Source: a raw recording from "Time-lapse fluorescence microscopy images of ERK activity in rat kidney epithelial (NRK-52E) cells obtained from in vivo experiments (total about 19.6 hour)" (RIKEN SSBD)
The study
The authors examined ERK activity in single cells and its relation to cell density and proliferation. The cells are NRK-52E, a cultured rat kidney epithelial line, expressing a CFP/YFP FRET biosensor of ERK activity. The archive's 'in vivo' is taken to mean living cultured cells.

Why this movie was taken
It is one of two deposited time-lapses without recorded treatment, following ERK activity in individual cells over many hours. Both panels show the same field. Left, grey: CFP + FRET intensity, showing where the sensor is, not ERK activity. Right: FRET/CFP ratio as hue, from blue (1.4 or less, low) through cyan, green (1.75) and yellow to red (2.1 or more, high); brightness follows intensity. The sensor is inferred to be nuclear EKAREV-NLS, so bright ovals are nuclei and cell outlines are not visible. One plane, 391 frames, 3 min apart, 0 to 19 h 30 min by file timestamps. Listed scale 0.185 µm per movie pixel, uncertain. Medium and plating density are unknown. Images were background-subtracted, ratio channels smoothed, enlarged 4x, with fixed contrast and no bleach correction. Hue is unreliable in dim objects and at rims; the sensor also responds to CDK1, so ratios around mitosis are ambiguous.

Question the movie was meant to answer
How does ERK activity in individual cells behave over time without a recorded stimulus, and how does it compare between cells?

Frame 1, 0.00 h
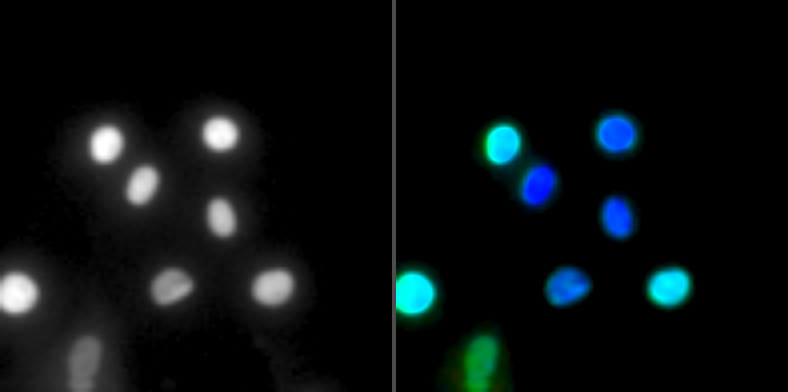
These are NRK-52E kidney epithelial cells, each reporting its own ERK activity from the nucleus. Growth factor receptors normally drive ERK through Ras, Raf and MEK; active ERK enters the nucleus and helps switch on genes for proliferation, while phosphatases and negative feedback shut it off. When ERK phosphorylates the sensor, a binding domain within it folds onto the phosphorylated site, bringing CFP and YFP together and raising FRET/CFP. Phosphatases reverse this, so the ratio follows the kinase-phosphatase balance. Other work on this line describes sporadic ERK pulses, some spreading to neighbours; this recording asks what cells do without a recorded stimulus.

Eight nuclei are visible, with gaps between them, though unseen cytoplasm may still touch. ERK activity is low to moderate and already differs between cells: four nuclei sit near the bottom of the ratio range, three are moderately higher, and none is near the top. The closest pair contrasts sharply, so proximity has not equalised their activity. Sensor amount alone does not explain this, since one of the brightest nuclei has a low ratio. The dim, elongated nucleus reads higher still, but unreliably. No nucleus is obviously mitotic. One frame cannot distinguish stable differences from cells caught at different phases of pulsing.

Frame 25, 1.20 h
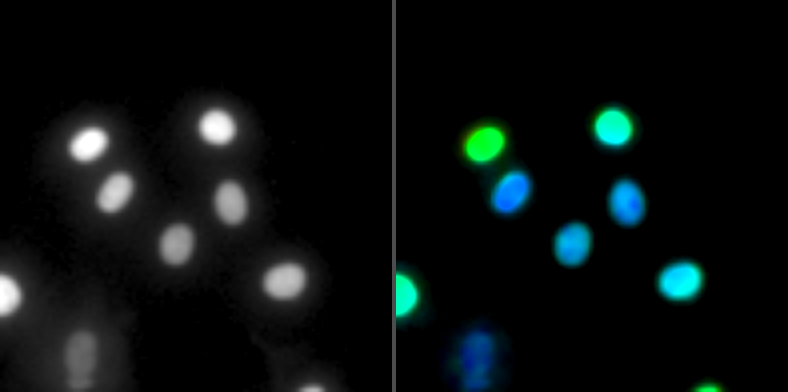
Most of these cells fire discrete ERK pulses, so much of the contrast at the start reflected pulse phase rather than fixed differences. The two uppermost nuclei reach high ratios by about 0.4 h; the cell below the right-hand one and the cell at the left edge peak near 0.6 h, and the central and lower-right cells follow at 0.8 to 1.0 h. Pulses last roughly half an hour and can collapse within about 12 minutes, which fits phosphatases and negative feedback onto Raf or Sos catching up with a burst of Ras-Raf-MEK signalling. The upper-left cell rises again by 1.0 h, so it can re-fire.

The staggered peaks could mean activity spreading between cells, in other work through shed EGFR ligands, but independent firing is not excluded. The upper-left cell's closest neighbour stays low throughout, so proximity alone is insufficient. No nucleus looks mitotic, making CDK1 an unlikely cause. The central nucleus loses its notch and moves toward its neighbours, indicating a motile cell.

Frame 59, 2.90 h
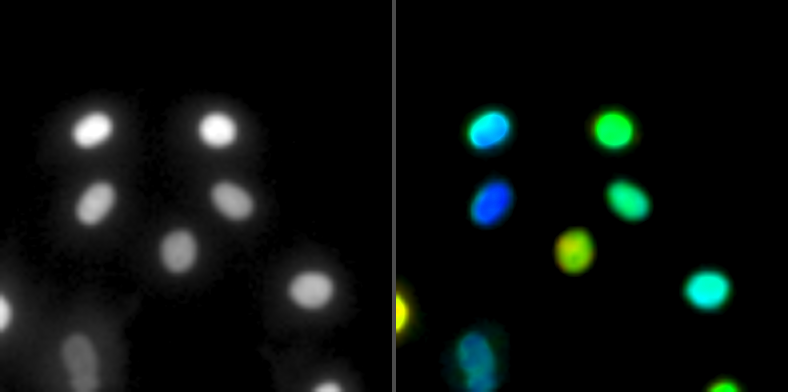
ERK keeps pulsing without a settled rhythm, and the same cells re-fire. The upper-right cell fires at 1.35 h, the cell below it at 1.4 h, the lower-right cell at 1.45 h and the central cell at 1.75 h. In a second round the cell below the upper-right one peaks again at 2.0 h, the lower-right cell at 2.15 h and the central cell more strongly at 2.2 h. The order recurs, as short-range relay would give, but the upper-right cell stays at a moderate level in the second round and two rounds do not exclude coincidence.

The upper-left cell's quiet neighbour can also fire, weakly at 1.65 h and strongly at 2.65 h, so its earlier silence was temporary rather than an inability to respond. The pair's nuclei have meanwhile moved apart. The left-edge cell's ratio climbs gradually from about 2.2 h.

Between 2.5 and 2.55 h the lower-right nucleus abruptly loses about a third of its signal as sensor spreads around it, then refills over some 20 minutes without dividing. Most of the cell's total signal remains, so transient nuclear-envelope leakage and re-import fit better than a focus change.

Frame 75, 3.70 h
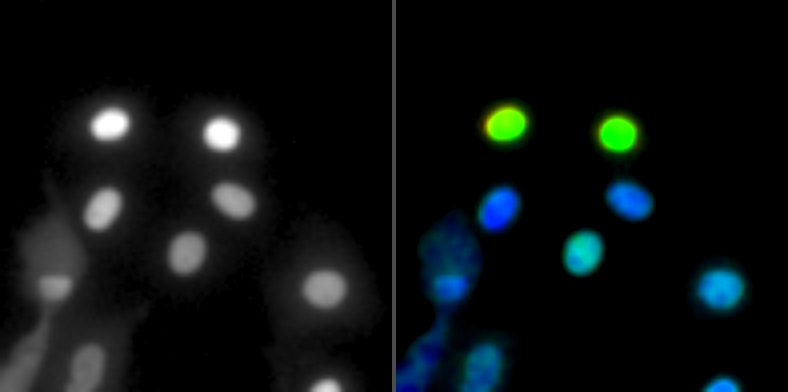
The left-edge cell divides. At 2.95 h its sensor escapes the nucleus and by 3.05 h fills the cell, as nuclear envelope breakdown would allow; the body stays spindle-shaped rather than rounding fully. Its ratio sits at the top of the range until about 3.2 h, then falls steeply as the cell constricts; by 3.4 h two daughters are joined by a narrow neck, and by 3.45 h the ratio is low. CDK1 activation followed by cyclin B destruction at anaphase probably explains this better than an ERK pulse. By 3.7 h the upper daughter is re-importing sensor into a compact nucleus, so its envelope has resealed.

The lower-right nucleus bulges at 3.3 h and within three minutes spills sensor throughout its cytoplasm, then refills without dividing. Bulge, then sudden spill, supports envelope rupture; in other cells blebs usually form first and lead to repeated ruptures (PMC13761373). Its ratio was already falling from a peak at 3.1 h, so the pulse was ending before the leak.

Interphase pulsing continues: the central, upper-left and lower-right cells and the cell below the upper-right one all peak near 3.0 to 3.1 h, while the quiet neighbour stays low beside the dividing cell.

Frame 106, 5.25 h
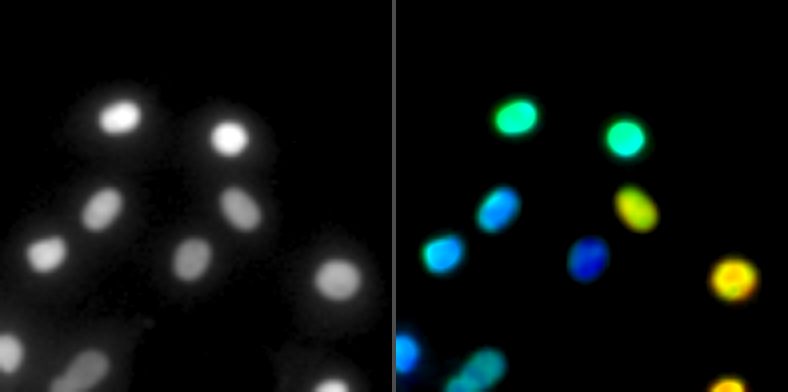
Both daughters rebuild their nuclei and switch ERK back on as they leave mitosis. The upper daughter has refilled its nucleus by 3.95 h, already at a high ratio, while its sister is still importing sensor and catches up by 4.2 h. CDK1 should be low once nuclei have re-formed, so these rises more likely report ERK, perhaps driven by early-G1 respreading and adhesion. The upper daughter is low by 4.75 h, just as its sister peaks, so shared origin does not keep them in step. The upper-left cell's neighbour stays fairly low beside the active daughter, which argues against obligatory spread.

Elsewhere, the upper pair fall, then re-fire at different times. By 5.25 h the cell below the upper-right one and both right-hand lower cells are high while the central cell is at its lowest; local spread or coincidence could explain this.

The lower-right nucleus leaks twice more, at 4.2 h and again at 4.55 h before it has fully refilled. The dim elongated cell also shows cytoplasmic sensor, clear at 4.5 to 4.75 h, then a constricted nucleus, so fragile envelopes may not be unique to one cell.

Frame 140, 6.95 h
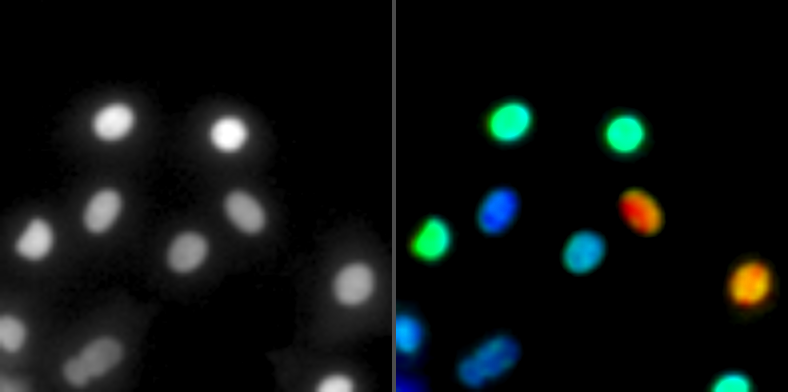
The lower-right cell suffers its most complete nuclear leak yet and recovers. Its nucleus is intact at 5.9 h; at 5.95 h most sensor has escaped, by 6.1 h it fills a broad, flat cell, by 6.4 h one nucleus is refilling, and by 6.95 h most sensor is back. So abrupt an onset, with no rounding or second nucleus, fits envelope rupture, resealing and re-import better than mitosis, though a brief failed mitosis is not excluded. Its high ratio during refilling may mix ERK activity with sensor mixing between compartments. The dim elongated cell also leaks mildly, then recovers its nuclear signal.

Several cells fire around the same moment. The upper-right cell peaks at 6.0 h and the upper daughter spikes to the top of the range at 6.05 h; the quiet neighbour beside that daughter follows modestly at 6.2 h, having fired alone at 5.45 h, then falls to its lowest by 6.65 h. A relayed signal could explain the follow-on pulse, but one case is weak evidence. The other daughter peaks only at 6.35 h. The cell below the upper-right one climbs in steps for over an hour to its highest ratio here, so successive ERK bursts can also build up, perhaps under slower feedback or sustained receptor input.

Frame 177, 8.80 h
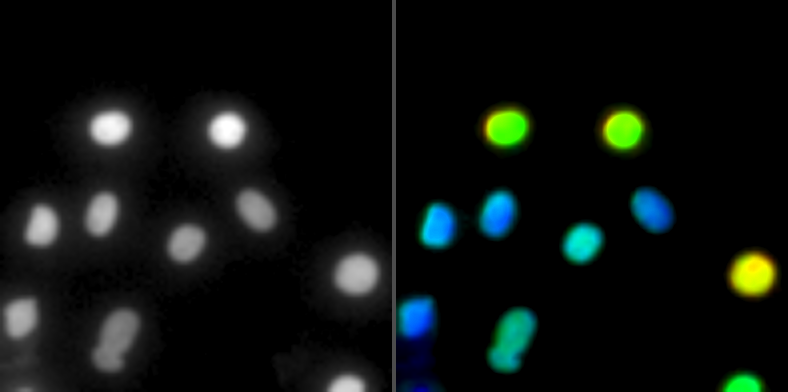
ERK fires in a cluster of cells within about 25 minutes, while the upper-left cell switches to sustained activity. The quiet neighbour peaks at 7.85 h, the two lower right-hand cells at 7.9 to 7.95 h, the upper-left cell at 8.05 h, the cell below the upper-right one at 8.1 h and the adjacent central cell at 8.25 h. Short-range spread or shared input could group these pulses, but the upper-right cell and both daughters stay low, so the response is not field-wide. The two lower right-hand cells have dipped together by 8.25 h and both rise again.

The upper-left cell does not drift upward: after small pulses at 7.15 and 7.5 h it drops, then rises steeply between 7.65 and 8.05 h and holds a moderate-to-high plateau to 8.8 h. One pulse can therefore pass into sustained signalling, perhaps through continued receptor input or weak feedback. The cell below the upper-right one instead collapses from its 7.0 h peak by 7.25 h.

The upper lower-right nucleus stays intact, so its swings more likely report ERK than leakage. Both daughters are low from 7.55 h, so their post-mitotic activity was not sustained. The dim elongated nucleus leaks at 8.1 to 8.2 h and refills by 8.5 h, again suggesting rupture and repair.

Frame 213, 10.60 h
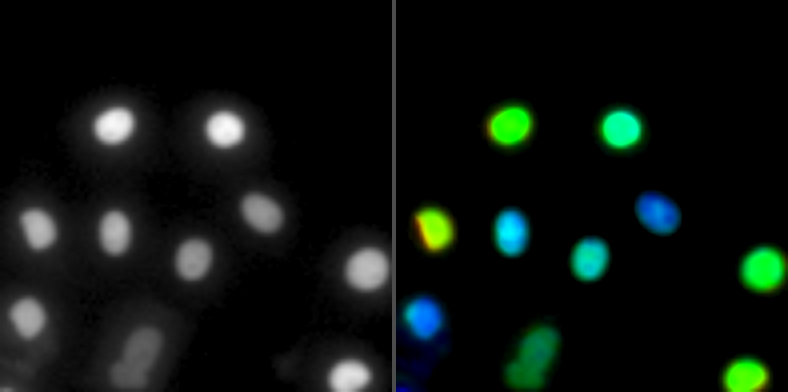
Neighbouring cells fire ERK in two loose clusters rather than one steady sequence. The central cell and the leftmost row cell, which is the upper daughter of the earlier division, peak at 8.9 to 8.95 h, the upper-right cell at 9.0 h, and the cell below it and both right-hand cells near 9.1 h. After another central pulse at 9.45 h, the upper-left cell, the quiet neighbour, the upper-right cell, the cell below it and the central cell peak between 9.9 and 10.1 h, and the upper right-hand cell reaches the top of the range at 10.3 h. The central cell leads the first cluster and comes late in the second, so no fixed order runs along the row; shared input or fast short-range coupling fits as well as relayed EGFR-ligand shedding, and coincidence remains possible. The upper daughter fires again, alone among the row, by 10.55 h.

The upper right-hand cell's intact, undivided nucleus favours ERK over CDK1. The upper-left cell's plateau ends after about 9.1 h and gives way to fluctuations, suggesting that feedback limits it.

The lower left-edge cell, the other daughter, leaks sensor suddenly at 9.7 h while its ratio is low and refills over about half an hour without dividing, so rupture need not accompany an ERK pulse. The dim elongated cell leaks at 9.4 h, recovers, and leaks again by 10.6 h.

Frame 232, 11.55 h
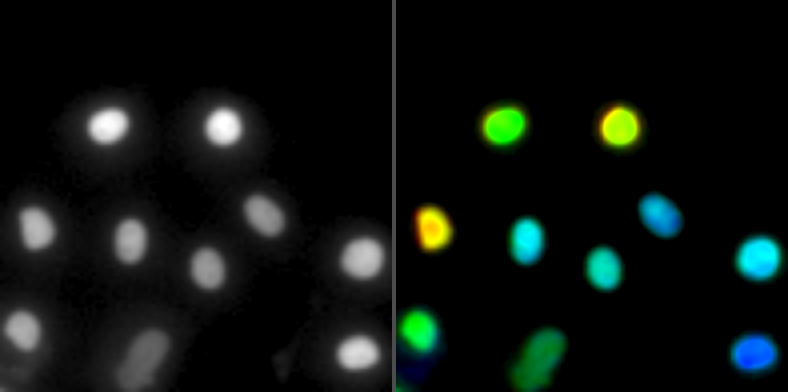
ERK fires in another local cluster, then shuts off within minutes. The central cell spikes at 10.7 h, the cell below the upper-right one rises modestly at 10.8 h, the next cell leftward at 10.85 h, and the upper-left cell peaks at the top of the range at 10.95 h. These three row cells are low by 11.1 h. The order runs outward from the central cell, as short-range relay with fast negative feedback would give, but shared input or chance remains possible. The upper-right cell fires equally strongly at 11.4 h while the cell below it stays low, so spread is not obligatory.

Slower behaviour coexists with these pulses. The leftmost row cell, the upper daughter, stays fairly high throughout with small rapid swings, suggesting sustained input with fast feedback on top. The lower of the two right-hand cells declines from 10.6 to 11.45 h with an intact nucleus, and the upper one is falling too from about 11.05 h, perhaps as upstream drive fades. The lower left-edge cell rises only at 11.4 to 11.55 h.

The dim elongated cell leaks most at 10.9 h and has largely refilled by 11.1 h, consistent with rapid envelope repair. No cell divides.

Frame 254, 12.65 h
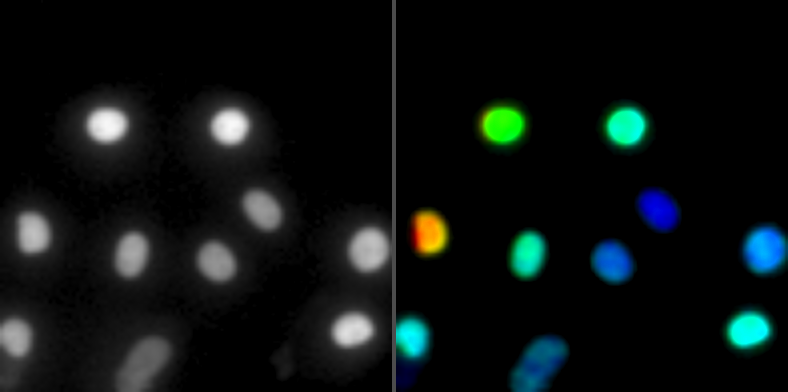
ERK activity is now concentrated on the left, while the central and right-hand cells fall quiet or pulse only briefly. The leftmost row cell stays moderate to high with repeated swings and climbs again at 12.65 h, suggesting persistent receptor input or weak feedback. The central cell drops between 11.9 and 12.3 h and stays low, and the cell below the upper-right one reaches its lowest ratio here at 12.65 h after a small pulse at 12.3 h. Bleaching would not easily explain such selective falls.

The row pulses together near 11.65 to 11.8 h: strongly in the leftmost cell and the one beside it, weakly in the central cell and the cell below the upper-right one. The lower-right cell peaks with them and falls back within about half an hour, as fast phosphatase action and feedback would allow. Such graded, near-simultaneous pulses fit shared input or weak coupling, though not decisively.

At 12.15 h three left-hand neighbours, the upper-left cell, the leftmost row cell and the cell beside it, peak together, while the upper-right cell stays low, so any shared drive is local. The lower left-edge cell follows with a broader peak at 12.3 to 12.5 h. The dim elongated cell leaks at 11.65 and 12.2 h and refills each time. No cell divides.

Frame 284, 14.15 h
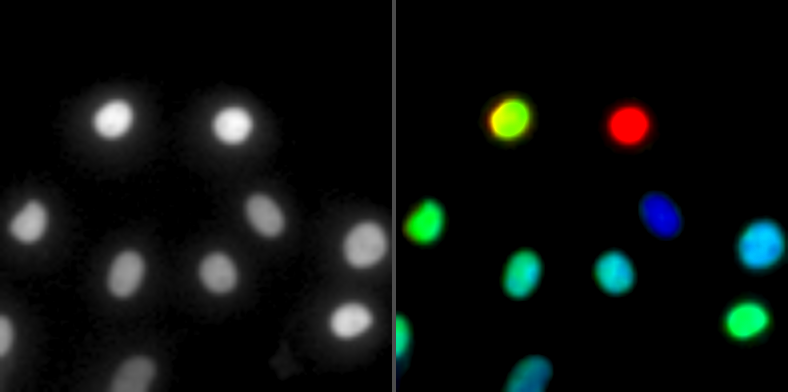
ERK activity spreads from the sustained pattern on the left to strong repeated pulsing in the upper pair, so the left-right split at 12.65 h was temporary. The upper-left cell fires at 12.8 and 13.25 h and again near 14.25 h, falling between pulses. The leftmost row cell stays fairly high until about 13.45 h, drops sharply by 13.65 h and is rising again at 14.15 h. Its sustained drive can therefore be cut within about 15 minutes, probably by fast dephosphorylation once MEK input falls.

The upper-right cell fires at 12.95 h, reaches the top of the range from 13.45 to 13.75 h, and returns there at 14.1 h after a partial dip. Falls between peaks and an intact nucleus favour ERK over CDK1, though a pre-mitotic contribution is not excluded. Near 13.3 to 13.4 h the cell below it, the central cell and the lower of the two right-hand cells are also high, and all three are low by 13.75 h. Shared input or relay is possible, but the upper right-hand cell stays low throughout, so responsiveness probably differs.

The dim elongated cell leaks sensor into broad cytoplasm near 13.0 and 13.4 h and largely refills by 13.65 h, another probable envelope rupture and repair. No cell divides.

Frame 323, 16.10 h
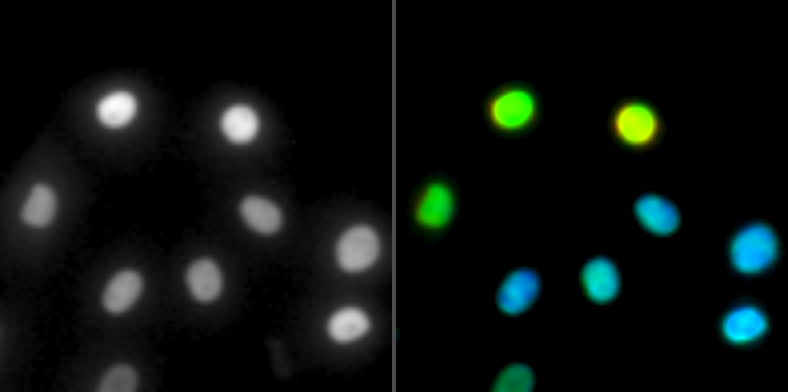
High ERK activity is most persistent in the upper pair, while other cells pulse briefly. The upper-left cell peaks at 14.8, 15.4 and 16.0 h with dips between, as quick negative feedback and re-firing would produce. The upper-right cell dips at 14.35 h, stays high until 15.5 h, drops to a moderate level at 15.65 to 15.8 h and is back at the top of the range by 15.9 h. Almost two hours without division makes the pre-mitotic CDK1 contribution raised earlier less likely. Lower down, the central cell spikes at 15.2 h together with the lower-right cell and, more modestly, the cell below the upper-right one, another local cluster. The upper right-hand cell stays low throughout, so active neighbours do not necessarily recruit others.

The leftmost row cell, the upper daughter, becomes another leaker. Its nucleus is angular with a small protrusion by 15.2 to 15.45 h; between 15.55 and 15.6 h it abruptly spills sensor into a broad cytoplasm, and it has largely refilled by 16.1 h without dividing, probably envelope rupture and repair. Its ratio reaches a low at 15.4 h and is recovering before the spill, so the ERK decline preceded the leak. It reaches a high ratio again at 16.0 h while still refilling. The dim elongated cell leaks again at 14.5 and 14.95 h.

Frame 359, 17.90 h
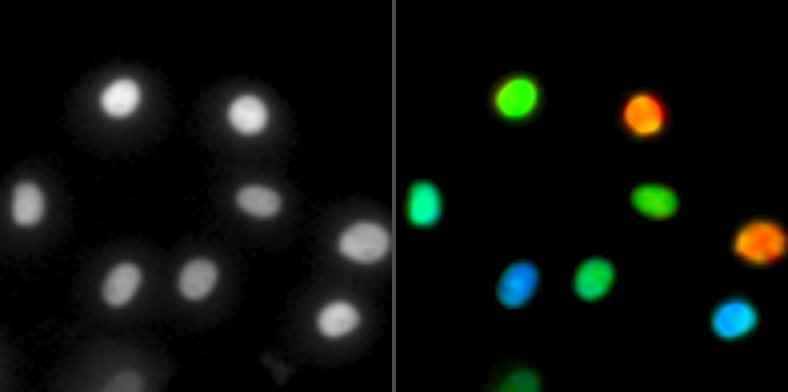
The upper-left cell fires ERK repeatedly, while the upper right-hand cell switches from silence to strong activity. The upper-left cell peaks at 16.4, 16.95 and 17.6 h and drops sharply between peaks, at 16.65 and 17.3 h. This resembles a feedback-driven oscillation with a spacing near 0.6 h, though three peaks do not establish a clock. The upper-right cell matches its first two peaks, dipping between them at 16.75 h, then stays high at 17.3 h as its neighbour falls, so any coupling is weak.

The upper right-hand cell, low since about 11.5 h, fires modestly at 16.4 h, falls, then reaches the top of the range by 16.95 h and stays mostly high, with a sharp dip at 17.5 h. Its earlier unresponsiveness was therefore temporary; its intact nucleus favours ERK, but pre-mitotic CDK1 remains possible. The lower-right cell beside it is low at 17.0 h and pulses only at 17.4 h, which leaves delayed relay or independent firing open.

The leftmost row cell keeps its sensor nuclear and peaks near 16.7 to 17.0 h, so its pathway still works after the probable rupture. The central cell pulses at 17.1 h. The lower-edge cell, the dim elongated one now partly out of view, leaks at 16.2, 16.55 and 17.9 h.

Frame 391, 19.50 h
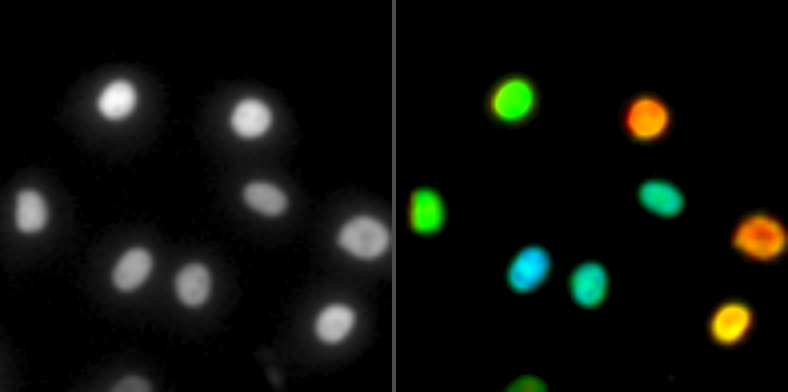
ERK activity ends the recording as it began, out of step between cells, with sustained and pulsatile modes side by side. The upper-right cell stays near the top of the ratio range except for a brief drop at 18.3 h, suggesting persistent receptor input that feedback can still interrupt. The cell directly below it pulses at 18.35, 18.65 and 19.3 h and drops low at 18.15 and 19.0 h, so feedback and phosphatases still switch it off beside a strongly active neighbour. The upper-left cell keeps pulsing, at 18.35, 18.9 and 19.35 h; with the preceding peak at 17.6 h the spacing ranges from 0.45 to 0.75 h. That fits a noisy feedback oscillator better than either a precise clock or rare random firing.

The upper right-hand cell is high with dips, then leaks sensor into its cytoplasm at 19.25 h and partly refills by 19.5 h without dividing, which makes the pre-mitotic CDK1 reading less likely. The lower-right cell below it, after modest pulses at 18.05 and 18.8 h, jumps from low to high between 19.15 and 19.45 h; a relayed signal is possible, but their earlier peaks do not coincide consistently. The lower-edge cell's nuclear signal also recovers from its leak.

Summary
Receptor input probably drives ERK through Ras, Raf and MEK in these kidney epithelial cells, while phosphatases and negative feedback shut it off. The nuclear sensor follows that balance. From the first hour most cells fire discrete pulses, many lasting about half an hour and sometimes collapsing within 12 to 15 minutes. Sustained activity coexists with them: the upper-left cell rises steeply between 7.65 and 8.05 h and holds a plateau to about 9.1 h, and the leftmost row cell stays fairly high from about 10.5 to 13.4 h. Cells also change mode. The upper-right cell fires isolated pulses for 13 hours, then is mostly high from 13.45 h, with brief drops. The upper right-hand cell, low from about 11.5 h, turns on between 16.4 and 17.0 h. From about 14 h the upper-left cell pulses every 0.4 to 0.75 h, a noisy rhythm.

One cell divides: its nuclear envelope opens at 2.95 h and the daughters separate at about 3.4 h. Its ratio rises and falls, probably through CDK1, and both daughters show high ratios by about 4.2 to 4.75 h before becoming low from 7.55 h. The upper daughter later becomes the sustained leftmost row cell. Four cells, including both daughters, leak sensor from the nucleus and refill without dividing.

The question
The movie answers partly. Without a recorded stimulus, ERK is irregular and differs between cells in timing, amplitude and duration. At 0.00 h neighbours already differ; at 14.15 h the upper-right cell is at the top of the range while the cell below it is near the bottom; at 19.50 h activity remains uneven. Most differences are not fixed, because quiet cells later fire. Pulses coincide across cells somewhat more often than independent timing would give, with clusters near 7.85 to 8.25, 8.9 to 9.1, 9.9 to 10.1 and 10.7 to 10.95 h. Only some run in a spatial order, and neighbours often stay silent, so weak local relay and shared input remain open. Related tissue shows EGFR- and protease-dependent ERK spread (PMC4337632). The late rise is selective: the upper-right and upper right-hand cells rise most, the cell below the upper-right one is unchanged and the lower-right cell is lower, which uniform bleaching would not easily explain. Few cells, unknown medium and one division prevent conclusions about density or proliferation.

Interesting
First, nuclei repeatedly lose sensor to the cytoplasm within one or two frames and refill over roughly 20 to 60 minutes (for example 5.95 to 6.95 h and 15.6 to 16.1 h). Most signal stays in the cell and one nucleus bulges just before leaking, so leakage is clear and envelope rupture and repair likely; mechanical stress or imaging damage could cause it. Co-imaging cGAS or BAF with a second NLS reporter, at different light doses, would test it.

Second, sister cells reactivate ERK after mitosis but quickly fall out of step (3.95 to 4.75 h). Respreading and adhesion may restart signalling, with local feedback separating the sisters. Confidence is low from one division; many divisions with FAK, EGFR or MEK inhibition, plus a CDK1-insensitive reporter, would help.

Third, individual cells switch between silence, pulses and sustained activity, perhaps through changing receptor input or feedback strength. The switching is clear, its cause unknown. Long tracks with a phospho-dead sensor control, a cell-cycle reporter, and EGFR or ligand-shedding inhibitors would separate these possibilities.

